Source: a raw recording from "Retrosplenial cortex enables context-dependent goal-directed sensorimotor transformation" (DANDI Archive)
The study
Thirsty head-fixed mice learn to lick for water within 1 s of a 3 ms deflection of one whisker, but only while one of two background noises plays (they alternate every 20 trials). Licking after a 10 ms tone is always rewarded. The authors ask how context changes the flow of cortical activity from sensation to movement.

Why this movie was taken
It is one excerpt of many sessions, not chosen for what it shows. Awake mouse PB189, left dorsal cortex through the cleared skull; anterior right, lateral up, midline along the bottom. jRGECO1a (line inferred): brighter means more population calcium; single cells are not resolved. One panel, dF/F minus each pixel's 25th percentile, -3.0% (black) to +7.6% (white). 200 frames, 0-29.85 s, each averaging 15 raw frames at 100 Hz (0.15 s), lightly smoothed; pixels 27.8 µm. Brown noise, whisker not rewarded: whisker deflections at 2.9 and 11.1 s (no lick response); tone at 19.5 s (first lick about 20.0 s, water); no-stimulus trial at 28.6 s (no lick response). Other movements are not listed. No haemodynamic, motion or bleaching correction was applied here, so blood volume and movement can alter brightness; the top right corner is outside the brain and can flicker.

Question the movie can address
Does brightness across dorsal cortex change around each event or between events, and if so where and when?

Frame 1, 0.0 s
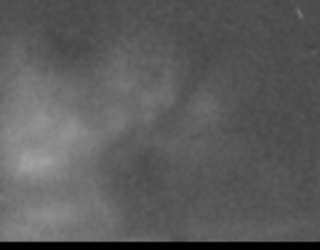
The dorsal cortex of this awake mouse is a sheet of linked areas: visual and retrosplenial cortex toward the back, whisker and body somatosensory cortex laterally in the middle, and motor and frontal areas toward the front. In other work, a whisker deflection reaches the contralateral barrel cortex through brainstem and thalamus within tens of milliseconds, then spreads to secondary somatosensory and whisker motor cortex; licking engages more anterior motor areas and often much of the dorsal cortex. Spiking opens voltage-gated calcium channels, and jRGECO1a reports the pooled calcium of cell bodies and neuropil, so the signal lags and outlasts the spikes. The experiment asks whether whisker input travels on toward licking circuits when brown noise marks it as unrewarded, compared here with a rewarded tone.

Before any listed stimulus, the cortex is already unevenly active. Posterior areas, probably visual and adjoining retrosplenial cortex, sit above their own low baseline, most strongly in a posteromedial patch; lateral somatosensory cortex is slightly raised, while frontal cortex lies near baseline. This probably reflects spontaneous activity, arousal or unlisted movement, although blood volume could contribute. One frame cannot show whether this activity is rising or fading.

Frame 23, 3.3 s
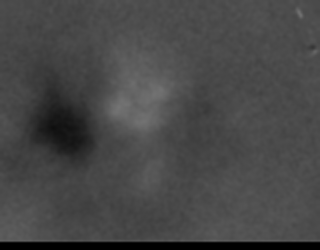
The cortex runs through a spontaneous burst, then gives a probable whisker response. Before any listed stimulus, calcium rises in patches across posterior, somatosensory and more anterior sensorimotor cortex, forms a lateral arc by 1.1 s that spares medial areas, then largely fades by 2.2 s. Unlisted movement or a change in arousal could drive this, with recurrent links recruiting several regions together.

A small anterior somatosensory focus is active from 2.2 s, so the 2.9 s deflection did not start it. By 3.0 s a second, compact focus appears behind it, where whisker somatosensory cortex is expected, rising from about its own baseline to 3%. It weakens by 3.2 s and merges into a broader patch by 3.3 s. In other work, deflecting one whisker evokes focal activity in primary and secondary whisker cortex (PMC8285666), so this is probably the sensory response, although one trial cannot exclude coincidence.

Medial cortex, probably limb and trunk somatosensory, already rises by about 2% in the 2.85 s frame, before the whisker focus is clear; body movement or arousal is likelier there. Frontal areas rise by less than 1%, giving no sign of strong spread toward licking areas.

Probable visual cortex swings from raised at 3.0 s to well below baseline at 3.3 s. Reduced spiking is plausible, though the timing alone does not tie it to the whisker.

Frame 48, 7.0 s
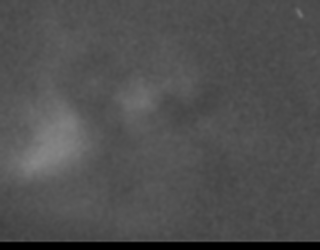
With no new listed stimulus, the cortex keeps fluctuating area by area, led by probable visual cortex. It falls to the display floor by 3.5 s, where the true depth is hidden, and stays low until 3.9 s. It is above baseline by 4.2 s; its anteromedial part remains raised to about 4.7 s while the posterior part sinks, and the whole area is deeply low again at 5.0 s. It rises at 5.6 s, dips at 5.8–6.0 s and recovers to a broad patch at 7.0 s. Large, confined swings within 0.15–0.3 s make blood-volume change a weak explanation. Alternating synchronous spiking and silence, as seen in quiet wakefulness in other work, is plausible, but movement artefact is not excluded.

Sensorimotor cortex follows a different course. The broad somatosensory patch shrinks to a small focus by 3.9 s; by 5.1 s somatosensory and more anterior areas are both raised, and at 5.4 s they form an active lateral arc. By 5.8 s a similar arc is low, so recurrent coupling may make these regions rise and fall together. Between these arcs, at 5.7 s, limb and trunk cortex is deeply low while somatosensory cortex just lateral to it is active, so the coupling is loose. With no stimulus for over 2 s, the anterior rise is probably spontaneous or movement-related.

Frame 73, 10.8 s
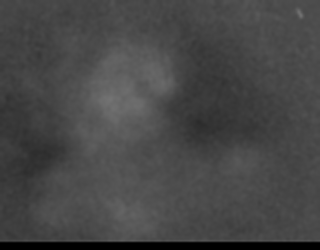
The cortex passes through large swings with no listed stimulus, and neighbouring areas take opposite states. Calcium in probable visual cortex is low at 7.7 s while a medial patch, probably limb and trunk somatosensory cortex, is raised; by 8.2 s three small foci remain in and around somatosensory cortex. By 9.0 s visual and sensorimotor areas are broadly active together. Whisker somatosensory cortex then flares at 9.2 and 9.5 s, to about 3%, with a return to baseline between and after; probable retrosplenial cortex sinks to about 2% below baseline at 9.3 s. Visual cortex peaks near 4.5% at 9.9–10.1 s, and by 10.2 s activity extends posteromedially, while somatosensory cortex sits in a deep trough beside a raised anterior sensorimotor arc.

At 10.8 s this pattern has reversed: somatosensory cortex is raised, and visual and anterior sensorimotor areas are low. This weakens the earlier idea that somatosensory and anterior areas simply rise and fall together. Local synchronous spiking and silence, shifting between areas, is plausible, perhaps with unlisted whisking; tissue motion could sharpen some edges.

Whisker cortex therefore flares strongly without a deflection, and is rebounding again 0.3 s before the one at 11.1 s, so raised calcium there afterwards cannot automatically be credited to the whisker.

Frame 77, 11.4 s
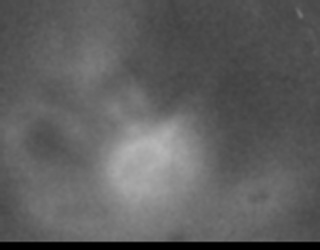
Within about 0.4 s of the 11.1 s deflection, the cortex moves from a widespread low to strong, medially weighted activity. The rebound flagged earlier had already faded by 10.9 s, so it does not simply carry over. At 11.1 s visual and posteromedial areas are deeply low, while a small curved somatosensory focus appears. That frame begins at about the deflection, so the focus could be an early barrel response or ongoing activity.

By 11.3 s calcium peaks sharply in whisker somatosensory cortex, at the same spot as after the first deflection and climbing from near baseline to about 3%. A lateral strip rises with it, including the expected site of secondary whisker cortex, and whisker motor cortex rises by about 2%. Primary and secondary whisker cortex are where other work sees the focal response to a single whisker (PMC8285666), so whisker input probably contributes, although similar flares occurred at 9.2–9.5 s without it. By 11.4 s the lateral signal is weakening while the broad medial patch, probably limb and trunk somatosensory cortex with adjoining parietal or motor cortex, strengthens sharply; more lateral anterior cortex stays low.

The medial peak suggests body movement or an arousal reaction following the deflection; a spontaneous swing remains possible. No lick response follows, so strong cortical activity need not mean licking.

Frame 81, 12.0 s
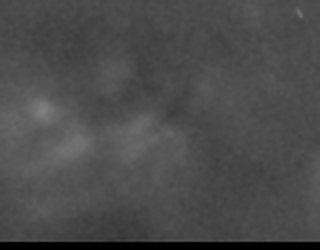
The medial burst shuts down within about 0.6 s, while activity shifts into posterior cortex. At 11.6 s calcium falls across the surrounding cortex, including the modest anteromedial rise, leaving the probable limb and trunk patch more sharply confined. By 11.7 s a lateral lobe has strengthened beside it in somatosensory cortex, about 0.6 s after the deflection. That is late for a direct whisker volley, so local spread, whisking or body movement is more likely. Both regions then fade together, and only a weak remnant is left at 12.0 s. As jRGECO1a outlasts spikes, firing probably dropped early, perhaps through inhibition and loss of recurrent drive.

Probable visual cortex behaves independently: a focus beside its low patch appears by 11.6 s and persists, a second grows anteromedially from 11.7 s, and the low patch between them partly fills in. Lateral frontal cortex stays near baseline throughout, so this burst shows no lasting spread toward licking areas, consistent with no lick response.

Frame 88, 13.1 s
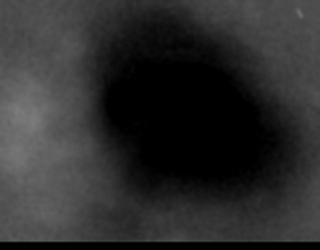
Much of sensorimotor cortex falls into a shared low state, the broadest trough so far, while the posterior part of probable visual cortex stays active. First, at 12.2 s, the visual foci join into a band and lateral anterior sensorimotor cortex rises weakly. Posteromedial cortex then drops sharply at 12.3 s, and the border between visual and whisker somatosensory cortex follows at 12.5 s; both have largely recovered by 12.6 s, as a new low appears in anterior sensorimotor cortex. By 12.8 s lows link the visual border, somatosensory cortex and this anterior region. They deepen around a spared somatosensory patch at 12.9 s, then engulf it by 13.1 s, reaching the display floor, so the true depth is hidden.

Synchronous loss of tonic firing, with recurrent excitation withdrawn across connected areas, is plausible. Blood volume could add a slow darkening after the 11.4 s burst, but it poorly explains lows that shift between areas, or a trough that deepens this far within 0.15 s; movement remains possible. Starting over 1 s after the deflection, this is unlikely to be direct whisker-evoked inhibition.

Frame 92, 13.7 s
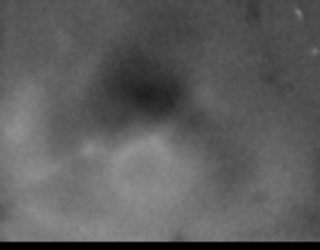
The sensorimotor low state breaks up within about 0.6 s, and areas recover in turn rather than together. Probable visual and posteromedial cortex strengthens first, at 13.2 s, while the trough retreats from its posterior side, leaving its deepest part medial and anterior. A small focus then appears at the posterior somatosensory border at 13.3 s but does not last: by 13.5 s the low has deepened again beside it, forming an arc from somatosensory into anterior sensorimotor cortex. By 13.7 s the medial territory, probably limb and trunk cortex as in the 11.4 s burst, rises above baseline, strongest along its lateral edge. The anterior arm has mostly refilled, leaving a residual low in lateral somatosensory cortex.

Local recurrent excitation or thalamic drive probably restarts firing area by area. This patchy, rapid recovery makes blood volume an even weaker main explanation, although movement remains possible. Coming over 2 s after the deflection, with no new stimulus, the rebound is probably spontaneous or movement-related.

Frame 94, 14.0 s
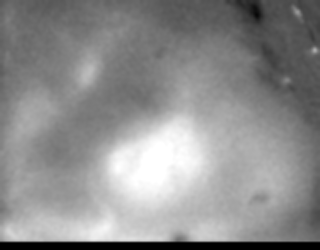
The medial recovery grows into a full burst within about 0.3 s, with no listed stimulus for almost 3 s. Calcium in the probable limb and trunk cortex rises strongly by 13.8 s and reaches the display ceiling by 14.0 s, so its true peak is hidden. Lateral somatosensory cortex refills from its trough to about 2% above baseline, still below its surroundings, while anterior sensorimotor and frontal areas rise to about 4%. A narrow focus grows in lateral posterior cortex from 13.8 s, and a posteromedial strip, probably retrosplenial, strengthens by 14.0 s.

The medial core and lateral posterior focus resemble the 11.4 s pattern, so that part of it does not require a whisker deflection. The sharp whisker-cortex focus of 11.3 s is absent here, which makes it the better candidate for a sensory response. Limb or trunk movement, with sensory feedback, motor signals and arousal recruiting a wider network, is the likeliest cause; a spontaneous rebound is possible. Frontal recruitment is broader this time, yet no stimulus calls for a lick. Sharper dark edges at the brain's frontal border hint at tissue motion, which alone poorly explains the large, area-shaped rise.

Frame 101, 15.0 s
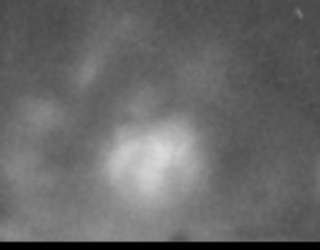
The body-related cortex fires in successive local pulses, then the wider network disengages and leaves the medial core to fade last. At 14.1 s the strongest calcium moves to the anterolateral part of the probable limb and trunk patch, and a separate focus appears just lateral to it in somatosensory cortex. Both weaken by 14.3 s. The anterolateral core surges again to the display ceiling at 14.4 s, with only a faint return of the lateral focus. By 14.8 s the peak lies posteromedially, and by 15.0 s the whole core is dimmer.

Repeated limb or trunk movements, each driving a different mix of sensory and motor circuits, would fit, though such fast dips may include tissue motion. Frontal and probable retrosplenial signals fall from 14.4 to 14.8 s as the dark frontal-border edges vanish, suggesting that a movement ended. The core outlasts those edges, so it probably reflects real calcium, from continued firing or slow indicator decay.

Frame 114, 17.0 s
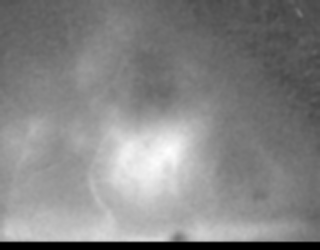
The body-related cortex re-ignites after only a brief lull, so the fade at 15.0 s was a pause within a longer active bout, not its end. By 15.3 s calcium dips across most of the cortex, but the probable limb and trunk core stays raised. The core restarts by 15.6 s, compact at first, while lateral somatosensory cortex stays low and the midline strip, probably retrosplenial and medial motor cortex, begins to rise. It regains its anterolateral part by 15.9 s.

By 16.4 s the core nears the display ceiling as nearly the whole cortex rises. A small somatosensory focus just lateral to it has largely faded by 16.6 s, leaving a relative low by 17.0 s, while the core persists.

Renewed limb or trunk movement with arousal is likely, as no stimulus is listed. Vessel-like lines sharpen from 16.4 s, so tissue shift or vessel dilation may inflate the global and midline rise; the core's earlier restart is better evidence of neural activity.

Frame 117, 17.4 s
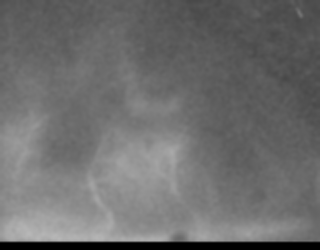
The body-related cortex winds down its renewed burst, losing about half its signal within 0.4 s, while whisker-side somatosensory cortex begins a small event of its own. Calcium in the probable limb and trunk core drops sharply by 17.1 s, from about 7% to 5%, holds or recovers slightly at 17.2 s, then falls to about 3.4% by 17.4 s, still above its surroundings. Falling limb or trunk drive, plus local inhibition, could reduce the firing; the interrupted decline hints at a last brief pulse. Most other cortex dims too, and a relative low opens in posterior cortex between the core and the persisting lateral posterior focus.

Somatosensory cortex just lateral to the core, a relative low at 17.0 s, fills faintly by 17.2 s and forms a small curved focus by 17.4 s. With no whisker deflection listed, self-generated whisking or spontaneous activity is plausible.

Vessel-like lines and the raised midline remain clear as the core fades, supporting a slower vascular or tissue-shift contribution there, separate from the core's neural burst.

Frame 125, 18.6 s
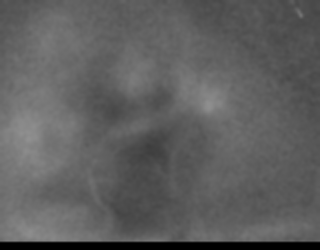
The cortex swaps its body-movement burst for a quieter state of small, shifting events outside the medial core. The probable limb and trunk core loses its remnant by 17.9 s and sinks close to its own low baseline by 18.6 s. The vessel-like lines and midline signal fade more gradually, as expected if slow vascular recovery or settling tissue follows the neural shutdown.

The curved somatosensory focus shrinks to a dot by 17.6 s, so it was brief. Calcium rises by 17.9 s in far lateral posterior cortex, perhaps auditory or lateral visual, and in anterolateral somatosensory cortex. At 18.0 s a second somatosensory focus joins it and a visual–parietal patch strengthens, becoming an oblique band by 18.1 s beside a new low. By 18.6 s that band has gone, broader visual activity remains, and a compact anterolateral somatosensory focus stands out, perhaps face or forelimb cortex.

Local spontaneous synchrony after movement ends is plausible; small whisker or face movements could contribute. All this precedes the 19.5 s tone.

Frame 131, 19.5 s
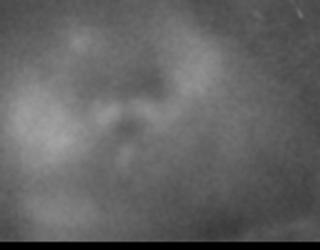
Visual cortex switches off and restarts within about 0.6 s, so much of the activity present at the tone began before it. At 18.8 s visual calcium shrinks to a compact posterior patch beside a new low. By 18.9 s that patch has collapsed too, while a deep trough occupies somatosensory cortex, the anterolateral focus fades and a small focus appears near the lateral edge of the limb and trunk territory.

Recovery starts at 19.1 s on the visual border facing somatosensory cortex and extends posteriorly by 19.4 s, pushing the remaining low posteromedially. This suggests recurrent excitation recruiting neighbouring cortex after a synchronous pause, though shared thalamic drive is possible. Anterolateral sensorimotor cortex is already rising by 19.4 s.

At 19.5 s these areas strengthen and somatosensory foci emerge, one at the whisker-cortex spot active after both deflections although no whisker was deflected. A lateral posterior focus also appears where auditory cortex is expected, its signal rising from 0.7 to 2.3%. This frame begins at about the tone, so an early sound response is plausible, but the ongoing rebound cannot be separated from it. Medial frontal cortex stays low, with the first lick still about 0.5 s away.

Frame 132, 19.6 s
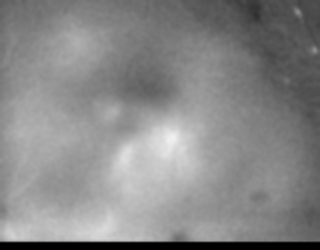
Within about 0.3 s of the tone, the cortex shifts from patchy rebound to a broad sensorimotor state, well before the first detected lick near 20.0 s. Calcium surges in the probable limb and trunk territory, strongest at its anterolateral core and a second focus along its posterolateral edge, where only a faint focus existed at 19.5 s. The probable retrosplenial strip rises too, and medial frontal cortex, low one frame earlier, climbs above baseline. The expected auditory area reaches 3.9%, its highest so far, and the whisker-cortex focus also reaches about 4%, while somatosensory cortex just anterior to it stays relatively low and visual cortex changes less.

The tone probably drove auditory cortex and triggered arousal and early body or whisker movement, perhaps including preparation to lick, through thalamic, neuromodulatory and corticocortical drive. Yet the 14.0 s burst looked similar medially without a stimulus, so coincidence is not excluded, and part of the auditory rise matches the general one. Dark spots and border edges return, suggesting that tissue shift adds to the widespread rise; it poorly explains the strong, localized medial foci.

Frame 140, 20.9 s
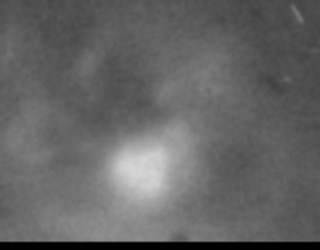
The body-related cortex peaks before the mouse's first detected lick, then activity shifts posteromedially while the wider network disengages. By 19.8 s the two foci in the probable limb and trunk territory merge into one burst at the display ceiling, and frontal cortex is modestly raised. Because this precedes the lick near 20.0 s, feedback from tongue or water cannot have started it; tone-triggered arousal, posture change or movement preparation is more likely.

The burst has fallen by 20.1 s, with its anterolateral part strongest, but the posteromedial part surges again at 20.3 s and holds through 20.9 s. That renewal and plateau suggest continued firing, not just slow indicator decay. A small anterolateral sensorimotor focus stands out at 20.4 s, perhaps face or forelimb activity during licking, then fades.

Lateral somatosensory cortex stays low throughout. The midline signal and frontal-border edges fade together between 20.4 and 20.7 s, so tissue shift probably inflated the midline rise.

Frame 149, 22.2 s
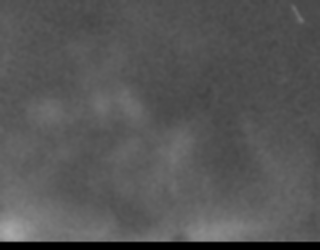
The body-related cortex winds down about 2.5 s after the tone, and whisker-side somatosensory cortex takes up small local events. Calcium in the probable limb and trunk core holds until 21.0 s, drops sharply by 21.3 s, declines more slowly to 21.8 s, separates into weak anterolateral and posteromedial foci at 21.9 s, and leaves only a faint anterolateral remnant by 22.2 s. The uneven fall suggests that firing waned in steps as limb or trunk drive and recurrent excitation ended; indicator decay would smooth each step. At 21.3 s tongue and jaw motor cortex and the anterolateral motor area rise again by about 1%, perhaps with continued licking or another movement, then fade to near baseline by 22.2 s.

A small somatosensory focus beside the core appears by 21.6 s, broadens by 21.9 s and gives way to paired foci at 22.2 s, with another in probable visual cortex. Self-generated whisking or spontaneous activity is plausible.

Patches along the midline jump at 21.3 s with the frontal rise and returning frontal-border edges, dip at 21.6 s and return at 21.8 s, outlasting those edges. Tissue shift or vascular change is likely there and may inflate the frontal rise, but retrosplenial and motor activity cannot be excluded.

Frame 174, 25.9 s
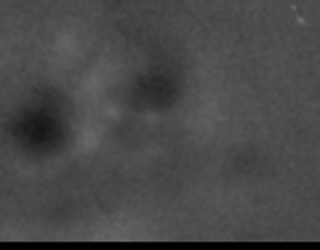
The cortex leaves its reward-period activity and returns to large, area-by-area swings led by posterior cortex, with no listed stimulus. Calcium in probable visual cortex rises broadly by 22.8 s alongside a somatosensory focus, then strengthens to about 4% by 23.4 s as that focus fades. By 24.0 s activity is strongest in far lateral posterior cortex, perhaps auditory or lateral visual, and raised posteromedially, while somatosensory cortex is low. Somatosensory cortex reverses by 24.8 s, forming an oblique band toward the visual border. Separate areas and a travelling wave remain hard to tell apart.

Local silences then come in turn. Visual cortex sags at 24.3 s while tongue and jaw somatosensory cortex is briefly active, a small posteromedial low follows at 24.6 s, and from 25.1 s a deeper trough occupies the posterior edge of visual cortex. It persists as a second compact trough opens in somatosensory cortex by 25.9 s, with a raised strip between them. Local synchronous pauses after firing, as in quiet wakefulness elsewhere, are plausible. Vessel-like lines fade by 24.0 s and the midline signal more slowly, so vascular or tissue-shift effects probably contribute early but poorly explain these separate late troughs.

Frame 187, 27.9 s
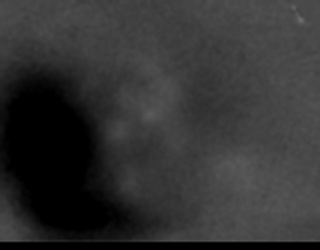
Posterior cortex swings from broad activity into its deepest and broadest low so far, with no listed stimulus; only the sensorimotor trough at 13.1 s covered more cortex. The two troughs of 25.9 s have mostly refilled by 26.3 s, and by 26.6 s calcium is raised along an oblique band from probable visual into somatosensory cortex, with a separate rise in probable retrosplenial cortex that is gone by 27.0 s. Visual cortex then breaks up: by 27.3 s a small low sits inside a raised ring, which brightens briefly at 27.5 s. By 27.6 s lateral visual and posteromedial lows flank a weak remnant, while a raised strip occupies sensorimotor cortex. Within another 0.3 s, both lows join into one trough at the display floor, its true depth hidden.

Neurons across linked visual and retrosplenial areas probably stopped firing together as recurrent or thalamic excitation collapsed. Somatosensory and limb areas dip less than 1% below baseline and anteromedial cortex stays near it, so the silence is regional. Such a rapid fall, without returning vessel lines or border edges, argues against blood volume or tissue shift as its main cause.

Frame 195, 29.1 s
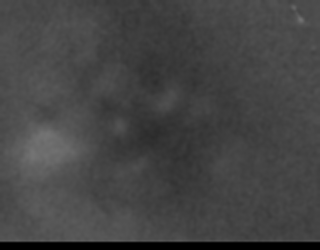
Posterior cortex leaves its deep silence in two steps, and the areas that fell together recover differently. By 28.1 s probable retrosplenial cortex is back near baseline, but probable visual cortex only partly refills and drops to the display floor again by 28.2 s, with a weaker, briefer dip along the posteromedial strip. Visual cortex then shrinks to a compact low that lasts through 28.8 s; it is almost refilled by 28.9 s and modestly above baseline by 29.1 s. Recurrent or thalamic excitation probably restarted firing, failed once, then held; the longer visual failure weakens the idea of one shared posterior silence.

Meanwhile, somatosensory cortex builds a local burst by 28.1 s that concentrates medially by 28.4 s. It collapses by 28.7 s, leaving a small low inside its former territory and then weak, scattered foci.

Nothing was delivered at 28.6 s, so the somatosensory collapse and visual rebound around it cannot be responses to a trial stimulus. They show how readily ongoing activity could mimic one. Apart from a faint anterior focus to about 28.5 s, frontal cortex stays near baseline, consistent with no lick response.

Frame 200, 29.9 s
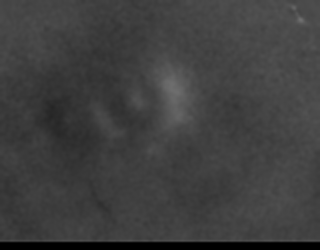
The cortex ends as it began, handing activity between areas with no stimulus. Calcium in probable visual cortex holds until 29.3 s, shrinks to an oblique strip by 29.4 s and gives way to a trough at its anterior border by 29.7 s. Probable retrosplenial cortex lights up only as visual cortex fades, from 29.4 to 29.6 s, again showing that these neighbours can switch separately.

Somatosensory cortex forms a curved focus by 29.4 s, shifts its peak anterolaterally by 29.6 s and weakens at 29.7 s. Within the next 0.15 s it produces an elongated burst, with weaker parallel strips behind it. Recurrent excitation after a brief pause, or self-generated whisking, is plausible; the recording ends before its course is known.

Frontal cortex stays near baseline. Across this excerpt, both deflections were followed by a focus at one whisker-cortex spot, and the tone by a rise as broad as the unprompted burst at 14.1 s. That spot also lit without a deflection, so single trials suggest a whisker response but cannot prove it or establish how context gates it.

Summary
The dorsal cortex works as linked areas whose populations fire and fall silent together locally, through thalamic input and recurrent excitation; jRGECO1a reports the pooled calcium, slightly delayed. In this awake mouse, visual, retrosplenial and somatosensory areas swung largely separately from 0 to 11 s, with visual cortex at the display floor at 3.5 s. After each whisker deflection, a compact focus rose by about 3% at the same whisker-cortex spot (3.0 and 11.3 s). Probable limb and trunk cortex rose around both, weakly at 2.9–3.0 s and strongly by 11.4 s, nearly gone by 12.0 s. A broad sensorimotor trough followed at 13.1 s.

The same medial territory burst again without a listed stimulus, at 13.8–15.0 s and 15.6–17.2 s, probably with body movement and arousal. After a quieter spell, the 19.5 s tone was followed by a wide rise at 19.6 s, peaking around 19.8 s, before the first lick near 20.0 s. The core persisted to 21.0 s and faded by 22.2 s. Area-by-area swings then returned, with a deep posterior silence at 27.9 s and a somatosensory burst at 29.9 s.

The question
The movie answers partly. Brightness clearly changes both around and between events. Both deflections precede a rise at one whisker-cortex spot; at 2.9 s it is distinct from an anterior focus already active, and at 11.1 s the expected secondary whisker area rises with it. This is probably the sensory response, but the same spot flared at 9.2–9.5 s and around the tone without a deflection. The medial activity after 11.1 s resembles the 14.0 s burst, which had no stimulus. The tone precedes a broad rise (19.6–19.8 s) that includes the expected auditory area, though activity was already rebounding at 19.4 s and the unprompted burst at 14.1 s was equally broad. Around 28.6 s, changes occurred with nothing delivered. Single trials, uncorrected blood volume and movement prevent firm attribution. With no rewarded-whisker context here, the movie cannot show how context changes cortical flow.

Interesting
1. Limb and trunk cortex bursts repeatedly while neighbouring lateral somatosensory cortex usually stays relatively low (17.0, 20.9 s; it joined briefly at 14.1 s). This could mean body-specific drive or lateral inhibition. The pattern is clear; its cause is uncertain. Limb and whisker video, somatotopic mapping and interneuron recordings or silencing would test it.

2. Posterior areas fall silent together at 27.9 s but recover differently by 29.1 s, with visual cortex failing again at 28.2 s and staying low to 28.8 s. Local recurrent circuits may control restart. I am moderately confident that this is neural; electrode recordings with pupil tracking and haemodynamic correction would distinguish synchronous pauses from vascular change.

3. Medial activity peaks before the detected lick and its posteromedial part persists to 21.0 s. It may reflect posture or arousal more than tongue movement. The order is clear in this one trial; meaning is speculative. Aligning many trials to tone, first body movement and lick, including tones without licking, would separate these.

